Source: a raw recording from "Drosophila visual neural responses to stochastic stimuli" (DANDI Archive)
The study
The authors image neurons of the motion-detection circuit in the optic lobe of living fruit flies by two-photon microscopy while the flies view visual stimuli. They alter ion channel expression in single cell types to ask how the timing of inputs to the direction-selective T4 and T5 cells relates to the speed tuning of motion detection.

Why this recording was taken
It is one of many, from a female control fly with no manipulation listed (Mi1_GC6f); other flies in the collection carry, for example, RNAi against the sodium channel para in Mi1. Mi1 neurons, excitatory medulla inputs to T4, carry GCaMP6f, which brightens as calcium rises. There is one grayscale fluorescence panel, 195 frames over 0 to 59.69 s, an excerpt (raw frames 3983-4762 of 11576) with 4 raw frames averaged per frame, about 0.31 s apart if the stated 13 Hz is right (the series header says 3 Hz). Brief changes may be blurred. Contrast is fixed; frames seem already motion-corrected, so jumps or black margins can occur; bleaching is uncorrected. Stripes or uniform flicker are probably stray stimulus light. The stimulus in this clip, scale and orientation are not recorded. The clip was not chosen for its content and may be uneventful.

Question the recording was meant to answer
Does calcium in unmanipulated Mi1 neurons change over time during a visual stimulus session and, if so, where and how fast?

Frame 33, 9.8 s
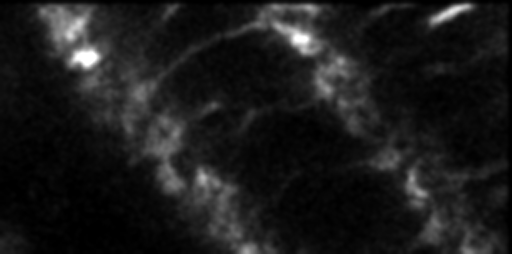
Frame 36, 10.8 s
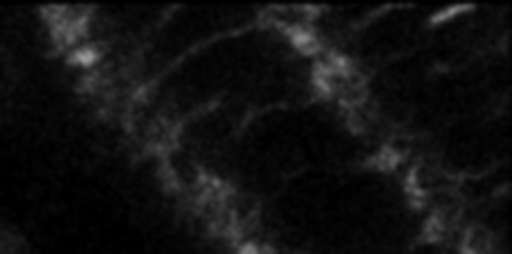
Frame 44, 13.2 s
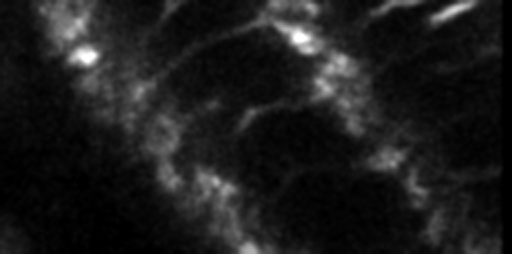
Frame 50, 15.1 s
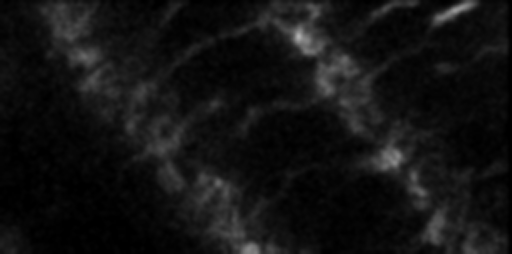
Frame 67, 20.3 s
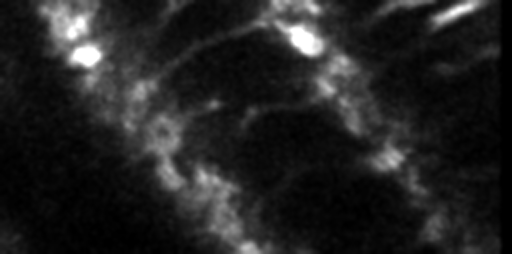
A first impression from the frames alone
Outermost arbor is often brightest when the rest of the Mi1 population is quiet. Seen: this arbor stands out around 6.8-8.3, 27.1-28.9, 39.1 and 47.7-49.2 s, when most arbors are dim, and changes little at some strong shared peaks such as 1.2 and 20.3 s. It also tends to be weak while its immediate neighbour, the compact arbor, is strong (30.5-33.8 s), and stronger when that neighbour is weak. The relation is not strict, since it is visible at 41.8 s and joined the rise at 53.5 s. Known: Mi1 is an ON cell. Inference: this column could see opposite or independent contrast in a spatially structured stimulus, receive lateral inhibition when neighbours are active, or be a differently tuned labelled cell. A tilted focus shift could exchange the two neighbouring arbors, and some of these frames show a wider black registration margin.

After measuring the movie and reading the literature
Edge Mi1 arbor follows its own rhythm
One patch of fly motion-circuit nerve branches at the edge of the picture looks bright when others are dim mainly because the others go quiet in a repeating 10-second cycle that it does not follow, and there is no evidence that it does the opposite.

What could not be tested comes first. There is no stimulus record, no local ON or OFF flash and no measure of focus, so any cause offered here is inferred. The one decisive test available, the signed correlation, went against the suggestion of opposition.

Mi1 cells repeat once per visual column, so arbors along a layer look at different points in space. The comma arbor has its own time course, shared with the neurite leading away from it (r=0.89) and the next arbor outward (0.75). But it is not brightest when others are quiet: 9 of its 39 brightest frames fall in the quiet third (chance 13), and its correlation with the population is weakly positive (0.20; 0.32 after motion regression). It is not negatively coupled to the compact arbor (0.17; 0.34). In only 1 of the 4 cited windows is it clearly above its own mean; it is raised at the 1.2 s shared peak, against the reader, and average at 20.3 s, as the reader said. Opposition of r=-0.37 would have been found; weaker opposition might be missed.

Why does it catch the eye? In this movie, 8 of 8 upstream regions follow a cycle of about 10 s, higher in the first half of 6 of 6 cycles. None of 5 outer regions does, including the compact arbor. When most of the field dims, an arbor staying near its average stands out. That the cited frames fall in the low half is partly circular, because dim surroundings made them conspicuous.

The likely explanation (about 65%) is that columns receive different visual input. Correlation falls with distance along the layer in 4 of 5 control movies including this one (p<=0.001), but not in the same fly's other movie (p=0.14), and only weakly in the para RNAi movie. A spot in the same fly's other movie has a strong 10 s rhythm (R2=0.68), consistent with stimulus timing but not proof.

Several measurements weaken this reading. The comma-population correlation is 0.05 in the first half of the clip and 0.48 in the second. Motion regression reduces the population cycle from R2 0.36 to 0.23, and 2 of 8 regions then fail the scan-corrected test. A dark background also cycles slightly. The comma's own rise at 6-10 s is unexplained. Averaging four frames cannot create an arbor-specific 10 s cycle, but could hide fast opposition; a 60 s excerpt gives only six cycles.

The nearest paper opened, PMC13211874, maps local Mi1 receptive fields with independent bars; separate columns behaving separately is what that predicts. The source paper itself could not be opened. What remains new is a description of one arbor in one clip, so the score is low.

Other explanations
1. Independence from a non-stimulus source: spontaneous, state-linked or cell-specific activity (about 15%). For: no stimulus record; correlation varies within the clip. Against: regular about 10 s cycle and step-like 5 s changes in the same fly.
2. Tilted focus shift or motion exchanging arbors (about 10%). For: z unmeasured; wider margins in 3 of 4 cited windows; motion regression weakens the population cycle. Against: no trade-off between comma and compact (r positive), stable arbor shape in the frames viewed, 82% of comma variance not explained by motion and trend.
3. Lateral inhibition (about 4%). For: after 31.4 s comma is 0.89x while compact stays high; one event. Against: frame-to-frame coupling +0.65; lagged r from -1.2 to +1.2 s never below -0.21.
4. Opposite polarity or differently tuned labelled cell (about 4%). For: a spot in the same fly's other movie is out of phase with part of its layer (r -0.38, -0.48, but -0.10 with a third region). Against: comma is raised at 1.2, 31, 53.5 and 54.5 s together with the population, and is not locked in the opposite phase.
5. Stray or scattered light (about 2%). For: a dark background region cycles too (R2 0.38). Against: its half-cycle difference is 0.0012 against comma mean 0.139; subtraction leaves r=0.18-0.19.

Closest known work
PMC13211874 (passages opened; eLife 2026): nearest. Same: Mi1 with GCaMP6f, two-photon; Mi1 spatiotemporal receptive fields with fast ON and slow OFF parts mapped with independent 5 degree ternary bars. Columns with separate local receptive fields should have separate time courses under spatial patterns. Differs: averages over cells; in the passages opened, no simultaneous between-arbor correlation and no 10 s cycle. What is left as new: only a description of one arbor in one clip, plus an unexplained about 10 s cycle; no new principle.
PMC6823504 (passages opened): Mi1 regions imaged at about 13 Hz; differs in using voltage and glutamate indicators and full-field binary stimuli, under which columns would be expected (inference) to share input.
PMC8371135 (passages opened): ON/OFF opponency in Tm2, Tm9 and CT1; bears on rival 4, not Mi1 arbors.
PMC5435463 (opening seen in searches, not opened): T4 connectome.
Arenz 2017 and Behnia 2014: only as cited in PMC13211874, not opened.

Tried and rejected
Lagged and frame-to-frame correlations, shift nulls, motion regression, exclusion of the 30-36 s and 5.3-10.6 s periods, background and spill subtraction, brightest-pixel core, split halves, half-cycles: none gave a negative comma-population or comma-compact correlation at zero lag. Small negatives occurred only at lags: to -0.17 with the population and -0.21 with compact.
Rejected wording: 'all four cited windows are comma rises' (1 of 4 clearly). 
Correction to my earlier account of rec_15982246: one motion-regressed comparison fell to -0.10, but a segment pair stays at -0.47 and 1 of 13 segments is below -0.2 after motion regression, so it did not simply vanish. 
rec_15982212 gave +0.39 with one choice of comparison regions and -0.10, -0.38, -0.48 with others; the sign depends on the region. 
The 10 s period was chosen after looking; the scan over 4-15.5 s periods corrects for this in the main movie only. 
RAW-DATA HANDLING: the clip is a single plane, so no z projection. Averaging 4 frames (0.31 s) can hide faster opposition and can raise correlations, but cannot create a 10 s cycle in some arbors only. The 60 s excerpt allows just six cycles and could give a chance low correlation. Smoothing and scatter can inflate neighbour correlation (22-44 px), and fixed contrast makes an average-bright arbor look prominent when others dim, which does contribute to the reader's impression. The region choice is mine.

